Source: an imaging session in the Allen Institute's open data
# Interneurons that quieten for strong gratings and ring at 5 Hz

Inhibition in visual cortex is usually expected to grow with the stimulus. In the upper layers of this mouse's primary visual cortex, most inhibitory neurons did the reverse. They were far more active in front of a plain grey screen than during high-contrast moving stripes. The stripes turned down 89% of them and turned up only 7%.

The same network had a second, faster behaviour. When the mouse sat still and a grating appeared, the interneurons often rose and fell together about five times a second. The rhythm all but vanished during running and on prolonged grey. Its frequency depended on how fast the stripes moved, although it did not follow them cycle by cycle.

## The cells and the experiment

Cortical interneurons fall into a few families. Parvalbumin (PV) cells inhibit the cell bodies of excitatory neurons, and somatostatin (SST) cells inhibit their dendrites. VIP cells mainly inhibit SST cells and are inhibited by them in turn. Lamp5 and Sncg cells are common near the surface. Because these families inhibit one another, a stimulus that excites one can silence another.

This five-month-old female mouse made the calcium indicator jGCaMP8s in inhibitory neurons of all families, so any family named below is a guess. Eight planes, each 400 µm wide, were imaged from 38 to 300 µm deep, covering layer 1 and layer 2/3. They held 430 cell bodies with a clear signal, counting cells seen in two planes once. Activity is given as ΔF/F, the percentage change in a cell's fluorescence from its baseline.

The mouse had no task. It was free to run on a disc and did so for 35% of the hour. It saw 1,093 drifting gratings in eight directions, each shown for 2 s and followed by 1 s of grey. In one kind of block, contrast varied from 5% to 80% at a drift rate of 1 Hz, meaning one stripe cycle per second. In the other, drift rate varied from 1 to 15 Hz at 80% contrast. Both blocks ran twice, with six minutes of grey at the midpoint. The logged grating times were 20 s early throughout and were realigned to the cells' responses. The log only numbered the conditions, so their order was inferred and checked against the responses.

## Strong gratings turn most interneurons down

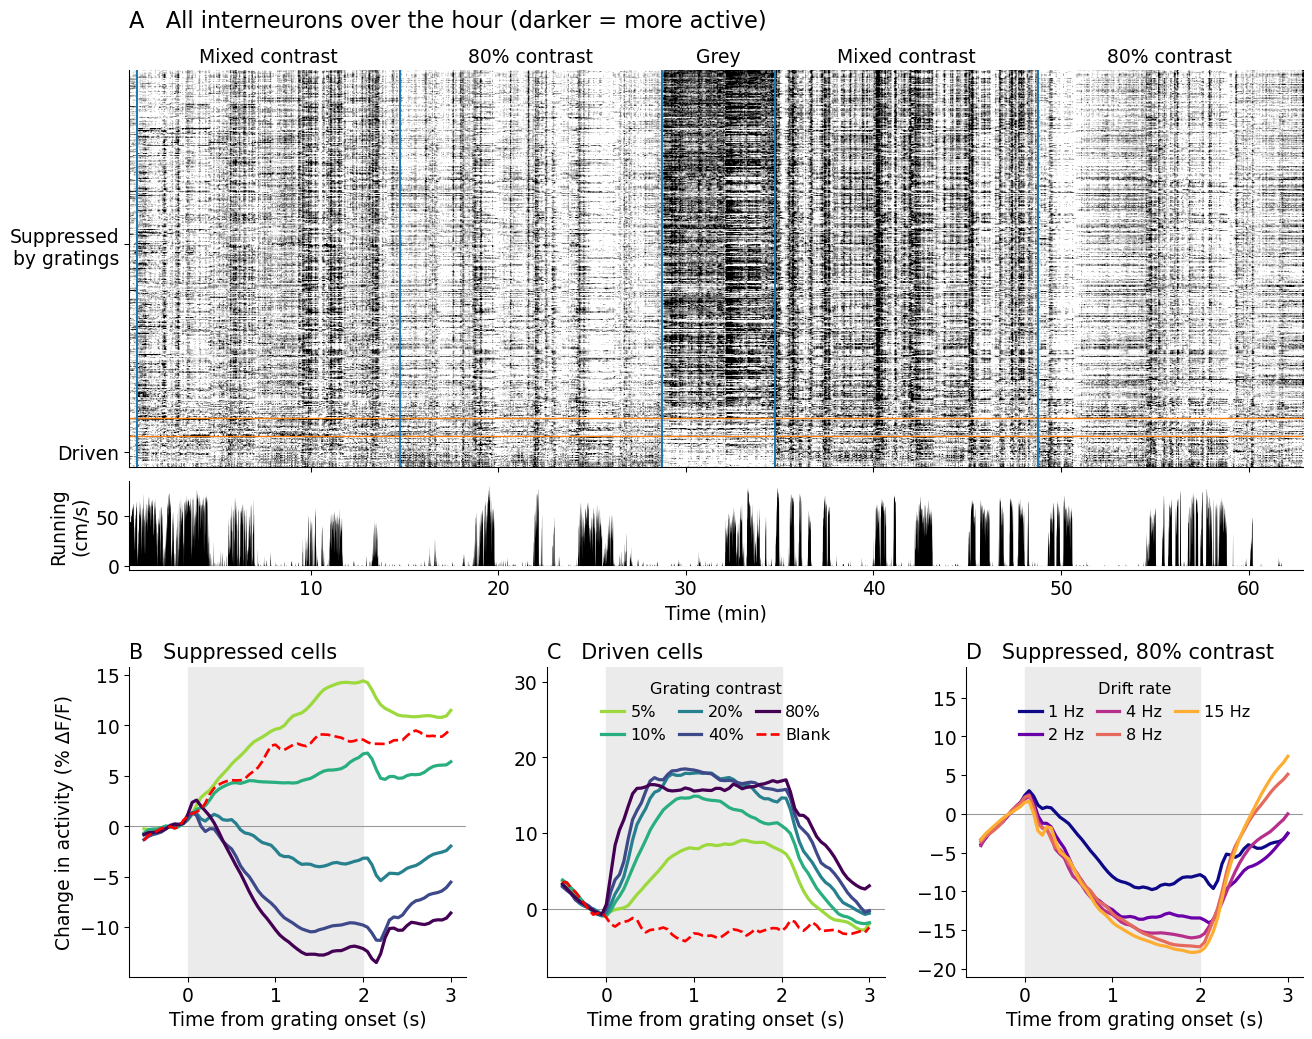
The grey interval stands out as the dark band in the middle of the hour (panel A). With the mouse still, the average interneuron sat at 37% ΔF/F during grey and at 9% during high-contrast gratings. With the mouse running, the values were 43% and 13%.

Across the 80% contrast blocks, 382 of the 430 cells were reliably suppressed relative to the moment before each grating, and 31 were driven. Of the cells found suppressed in one half of the session, 99% also fell in the other half. Suppression was nearly universal at the top, taking in 45 of 46 cells at 38 µm, and still reached 78% at 300 µm.

These counts pool all drift rates. The slowest gratings suppressed 76% of cells, and only about half during running. In the session's first two minutes suppression was missing: 12 strong gratings shown during running raised the population by 5% ΔF/F, against a 7% fall during later runs.

Suppression grew with contrast (panel B, where shading marks the grating). Responses declined with rising contrast in 384 cells and increased in 19. The decline appeared in 351 cells during stillness and 365 during running, so changes in locomotion do not explain it. Nor does light from the neuropil, the mesh of labelled fibres around each cell: 375 cells kept the effect when that signal was subtracted in full. At 80% contrast and 1 Hz, the cells gave a small blip of excitation and then sank, getting halfway down in about 0.7 s. That time includes the decay of the indicator.

Other work found that VIP cells are suppressed by large high-contrast gratings, while SST cells are driven by them (Millman et al., 2020, eLife). But nine cells in ten is far too many to be VIP cells alone. In a study that identified interneurons by their genes, responsive PV and SST cells were almost all excited by gratings, and only Sncg cells were uniformly suppressed (Bugeon et al., 2022, Nature). Those gratings lasted 0.5 s and spanned at most 60°. The ones here lasted four times as long and presumably filled the screen.

One explanation is that a large, sustained stimulus lowers the activity of the whole local network. Mouse cortex behaves as an inhibition-stabilised circuit, in which extra input to inhibitory cells can end up reducing their firing (Sanzeni et al., 2020, eLife). On this reading, most interneurons fall because they lose local excitation. Excitatory cells were not recorded, so this remains a hypothesis.

## Roughly half of the response to faint gratings is recovery

At first sight the interneurons seemed to favour faint stimuli, since 362 of them rose during 5% contrast gratings. But on 14 occasions in the same blocks the sequence skipped a grating, leaving a blank. The population then rose too, by 6.0% ΔF/F against 10.8% for the faint grating. In the suppressed cells the two time courses start together and then part (panel B, dashed line).

One second of grey is evidently too short for these cells to recover. The contrast of the previous grating affected their activity about 40% as strongly as the contrast of the current one. No effect was detectable from two gratings back.

True excitation was clear in a minority. Eighty-five cells, a fifth of the population, rose more for a faint grating than for a blank, and about 20 rose less. Cells picked for faint-grating responses in one half of the session rose by 13–17% for such gratings in the other half, and changed by about 4% or less on blanks. These cells responded best at 5–10% contrast and on average hardly at all at 80%.

Some may be the low-contrast VIP cells described by Millman and colleagues. The wider pattern suggests a circuit in which weak input adds excitation and stronger input recruits a suppression that overwhelms it.

## A small, deeper group is driven, but only partly mirrors the suppression

The 31 driven cells did the opposite of the majority (panel C). They were nearly quiet on grey and stayed active throughout a grating. They made up 12% of cells below 180 µm and 3% above it. Their response was 7% ΔF/F at the lowest contrast and had levelled off at about 16% by 20% contrast. Further contrast made them faster: the time to half of the peak shortened from 0.56 s at 5% contrast to about 0.1 s at 80%. Running doubled their response to a slow, strong grating, from 11% to 22%.

Their depth, their sustained response and their boost from running all fit SST cells. SST cells inhibit the other interneuron families, which makes this group a candidate source of the suppression.

The group's average does not track the suppression, however. Suppression kept deepening from 20% to 80% contrast, when the driven cells' average response had stopped growing. And as drift rate rose from 1 to 15 Hz, that response shrank from 15% to 4%, while the fall in the majority nearly doubled, from 7.7% to 14.5%. But the driven cells differed among themselves. Just over half preferred slow drift, while about a third preferred fast drift and climbed from 3% to 16% over the same range. These could supply the extra inhibition at high drift rates.

Fast gratings also let go differently (panel D). In the second after a 1 Hz grating ended, the suppressed cells regained about 5 percentage points. After a 15 Hz grating they regained 23 and overtook their level after slow gratings. One guess is that two processes are at work. Slow gratings may recruit local inhibition that lingers. Fast gratings may withdraw excitation, or recruit different inhibitory cells, in a way that ends promptly.

## In a still mouse, gratings set off a 5 Hz rhythm

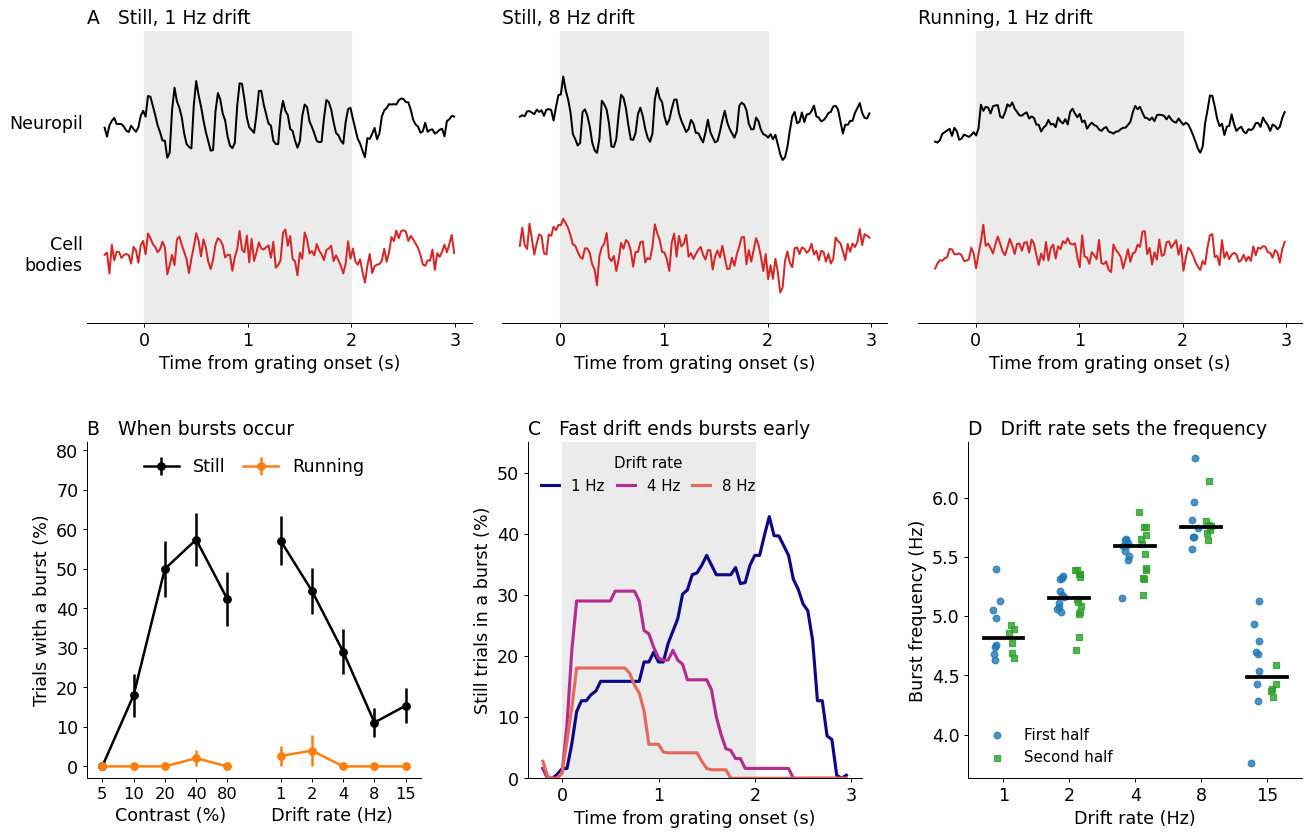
Panel A shows two clear examples of the rhythm and a running trial for comparison, with slow changes removed. The planes were scanned in staggered pairs, so together they sampled the shared signal 43 times a second, enough to resolve each cycle.

The session held 225 bursts, defined as strong oscillation of the neuropil lasting at least 0.6 s. A typical burst lasted 1.1 s at 4.7 Hz, and nine in ten lay between 4.2 and 5.5 Hz. In the deepest planes the neuropil swung by about 13% from peak to trough.

Slow gratings of at least 20% contrast produced a burst on 114 of 219 still trials (52%), but on only 2 of 175 running trials (panel B, which omits brief bursts at grating onset). At 10% contrast, 18% of still trials had one. At 5%, none of 50 did. Bursts filled 15% of still time during the grating blocks, yet none occurred in more than three minutes of stillness during the grey interval. Deep drowsiness seems not to be required, because bursts appeared on at least a third of still trials with effective gratings within 5 s of running.

The cell bodies took part, more weakly. With the neuropil signal subtracted in full, 290 cells (67%) still oscillated in step with it. They included most of the driven cells and most of the suppressed ones, so groups that moved in opposite directions over seconds moved together within each cycle. Brain movement is an unlikely cause, since it should brighten some cells and dim others. Fewer than ten cells moved against the rhythm, and the running disc showed no matching tremor. The rhythm does not cause the slow suppression, which was at least as strong on trials without a burst.

Bouts near 5 Hz are known from voltage recordings in mouse visual cortex. Some work ties them to the loop between thalamus and cortex, although their origin is disputed (discussed in Communications Biology, 2026, 9:216). Familiar stimuli are also known to promote them (Gao et al., 2021, Journal of Neuroscience). Here they were no more common in the second half of the hour than in the first.

A plausible mechanism is that the grating pushes a resting thalamocortical circuit into alternating silence and rebound, and that the arousal of running takes the circuit out of that range. The lack of bursts on grey may be particular to this animal or this one interval, because the 2026 study did find spontaneous bouts on a blank screen.

## Drift rate sets the rhythm's frequency and lifetime

The rhythm sped up as the stripes moved faster (panel D). Measured over the same early part of each grating, it ran at 4.8 Hz for 1 Hz drift, 5.2 Hz for 2 Hz, 5.6 Hz for 4 Hz and 5.8 Hz for 8 Hz. The scatter between trials was only about 0.2 Hz, and the rank correlation across 71 trials was 0.88. The two halves of the session agreed to within 0.1 Hz, and the cell bodies showed the same progression as the neuropil.

The network was not simply following the stripes, because an eightfold change in drift rate moved its frequency by only a fifth. The trend also broke at 15 Hz drift, where the rhythm dropped to 4.5 Hz. Cycles that outlasted a grating slowed to about 4.2 Hz.

Drift rate also governed how long the ringing went on (panel C). Early in a grating, 16–30% of still trials were in a burst at every drift rate. With 1 Hz drift the share then grew, reaching 34% near the end of the grating, and bursts often ran on into the grey. With drift of 4 Hz or faster, the share fell to about 4% or less.

This looks like an oscillator with a natural frequency a little above 4 Hz, which sensory drive speeds up. If each cycle ends when cells escape from a period of inhibition, stronger drive would let them escape sooner, and sustained drive might stop the cycle altogether. The early ending at 15 Hz, where the rhythm was slow, shows that this guess is incomplete.

## Running divides the suppressed majority

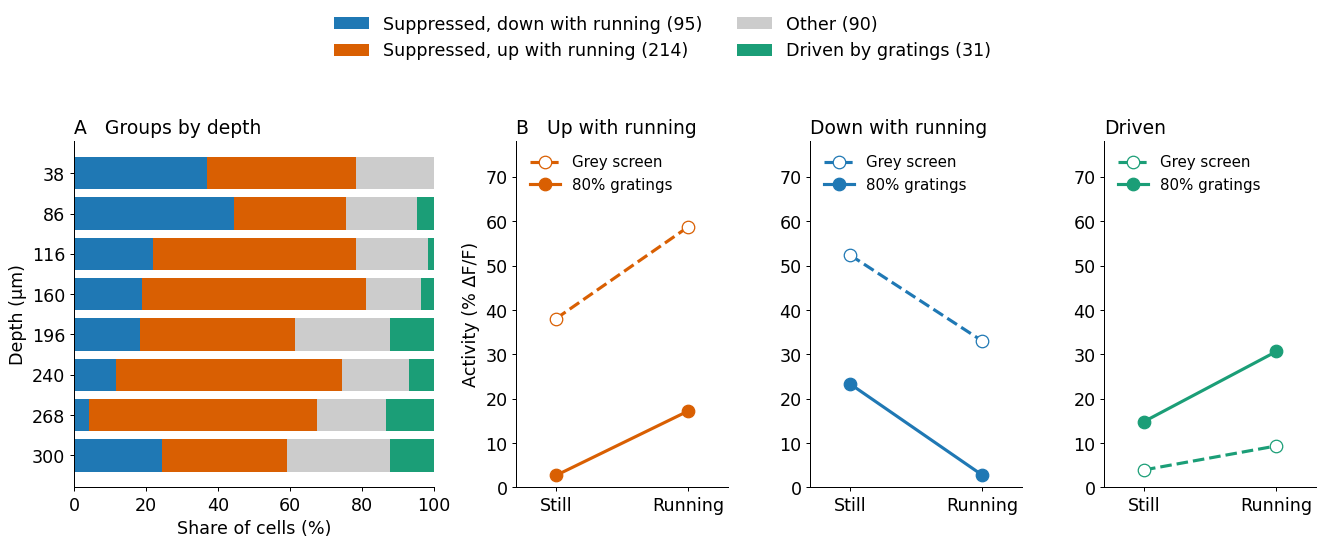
Cells that agreed about gratings disagreed about running. With the stimulus accounted for, running raised activity in 244 cells (57%) and lowered it in 104 (24%). Each cell's relation to running was stable between the halves of the session (correlation 0.84). Cells lowered by running were concentrated near the surface, making up 43% of those above 100 µm and 18% of those below (panel A).

Among the suppressed cells, 214 went up with running and 95 went down (panel B). During strong gratings these two groups traded places. The first rose from 3% to 17% ΔF/F when the mouse ran, while the second fell from 23% to 3%. The same opposition held on grey. A shift of focus is an unlikely main cause, because cells overlapping in neighbouring planes tended to change in the same direction (correlation 0.6).

The two effects had different time courses. The first group gained 21 percentage points in the first 15 s of a run, but kept half or less beyond 30 s. The second sank gradually, by 10 points and then 24. The population average gained 11 points and then lost them. Changes in blood flow could contribute to so slow a dimming.

The cells also shared much of their trial-to-trial variability. Two cells' fluctuations around their usual responses correlated at 0.26 on average (0.18 with the neuropil subtracted in full). This depended little on distance, falling from 0.28 for neighbours to 0.24 for cells more than 300 µm apart. One common fluctuation, which moved nearly every cell the same way, carried 30% of the variability and remained after running was accounted for. A second carried 15% and set the two running groups against each other.

The groups held together even when the mouse did not move. Sorted by running in the first half, cells correlated on second-half still trials at 0.28 and 0.33 within groups, but at 0.12 between them. The group that running lowers was also about 9 percentage points more active on trials with a 5 Hz burst, against 1–2 points for the other group.

The groups are probably two ends of a continuum, since the cells did not form sharply separate clusters. Bugeon and colleagues found such a continuum of state preference, aligned with gene expression, with some Lamp5 and PV types favouring quiet, oscillating states. The superficial cells that running lowers could be such Lamp5 cells. An arousal signal such as acetylcholine, acting oppositely on different cell types, could produce this pattern, but arousal was not measured apart from running.

## Weakly tuned cells still carry the stimulus together

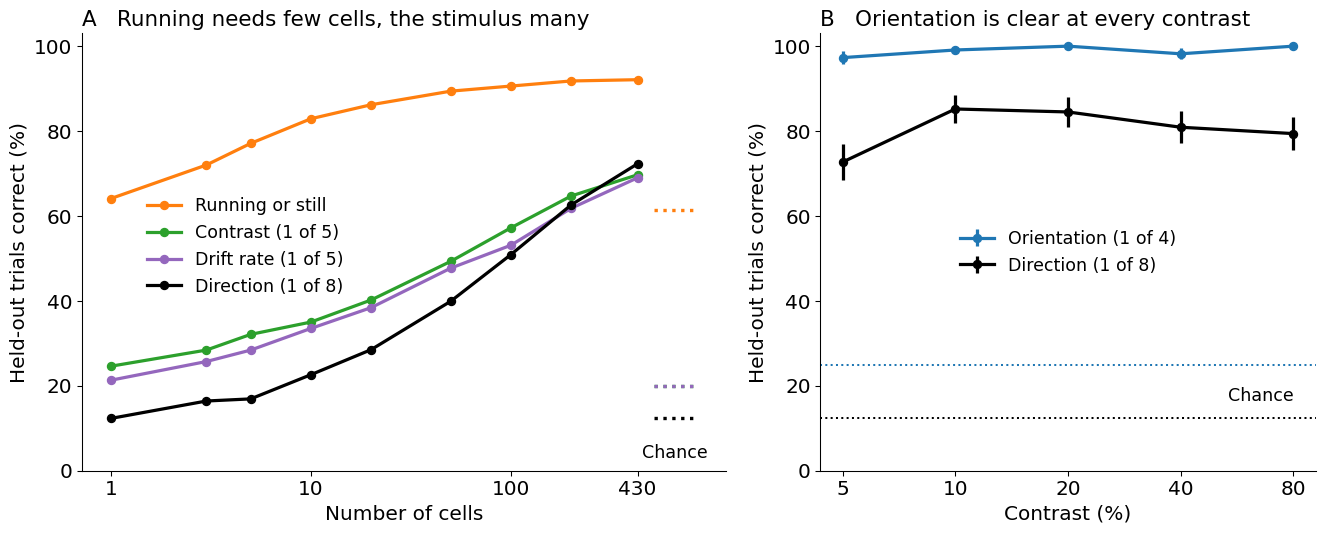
Almost no cell ignored the screen. Only 2 of the 430 showed no reliable response, although a completely silent cell could have gone undetected. Even if none of the 45 further cells set aside as too dim were suppressed, the suppressed share would still be 80%.

Direction of motion mattered to 333 cells, but only slightly. It explained about 3% of a typical cell's response variance once contrast, drift rate and running were allowed for, and more than 10% in just 23 cells.

Running could be read from a few cells, whereas the stimulus needed many (panel A). On held-out trials, 20 random cells told running from stillness 86% of the time, against 61% for always guessing still. For direction at high contrast, where chance is 12.5%, 20 cells gave 29%, 100 gave 51%, and all 430 gave 72% with no sign of a plateau. Nine in ten errors named the opposite direction, so the population knew the orientation of the stripes far better than which way they moved. The driven cells alone gave 58%, against 30% for an equal number of suppressed cells. Contrast and drift rate could each be read at about 70%, with chance at 20%.

Faint gratings were read almost as well as strong ones (panel B). In the contrast blocks, orientation was identified on 97% of trials at 5% contrast and on 98–100% at higher contrasts. Direction was identified on 73% of trials at 5% contrast and 79–85% above that.

Interneurons are thought to pool input from many differently tuned excitatory neighbours, which would leave each with only a small bias. Here hundreds of such biases preserved orientation across a sixteenfold range of contrast, while the overall level of interneuron activity fell.

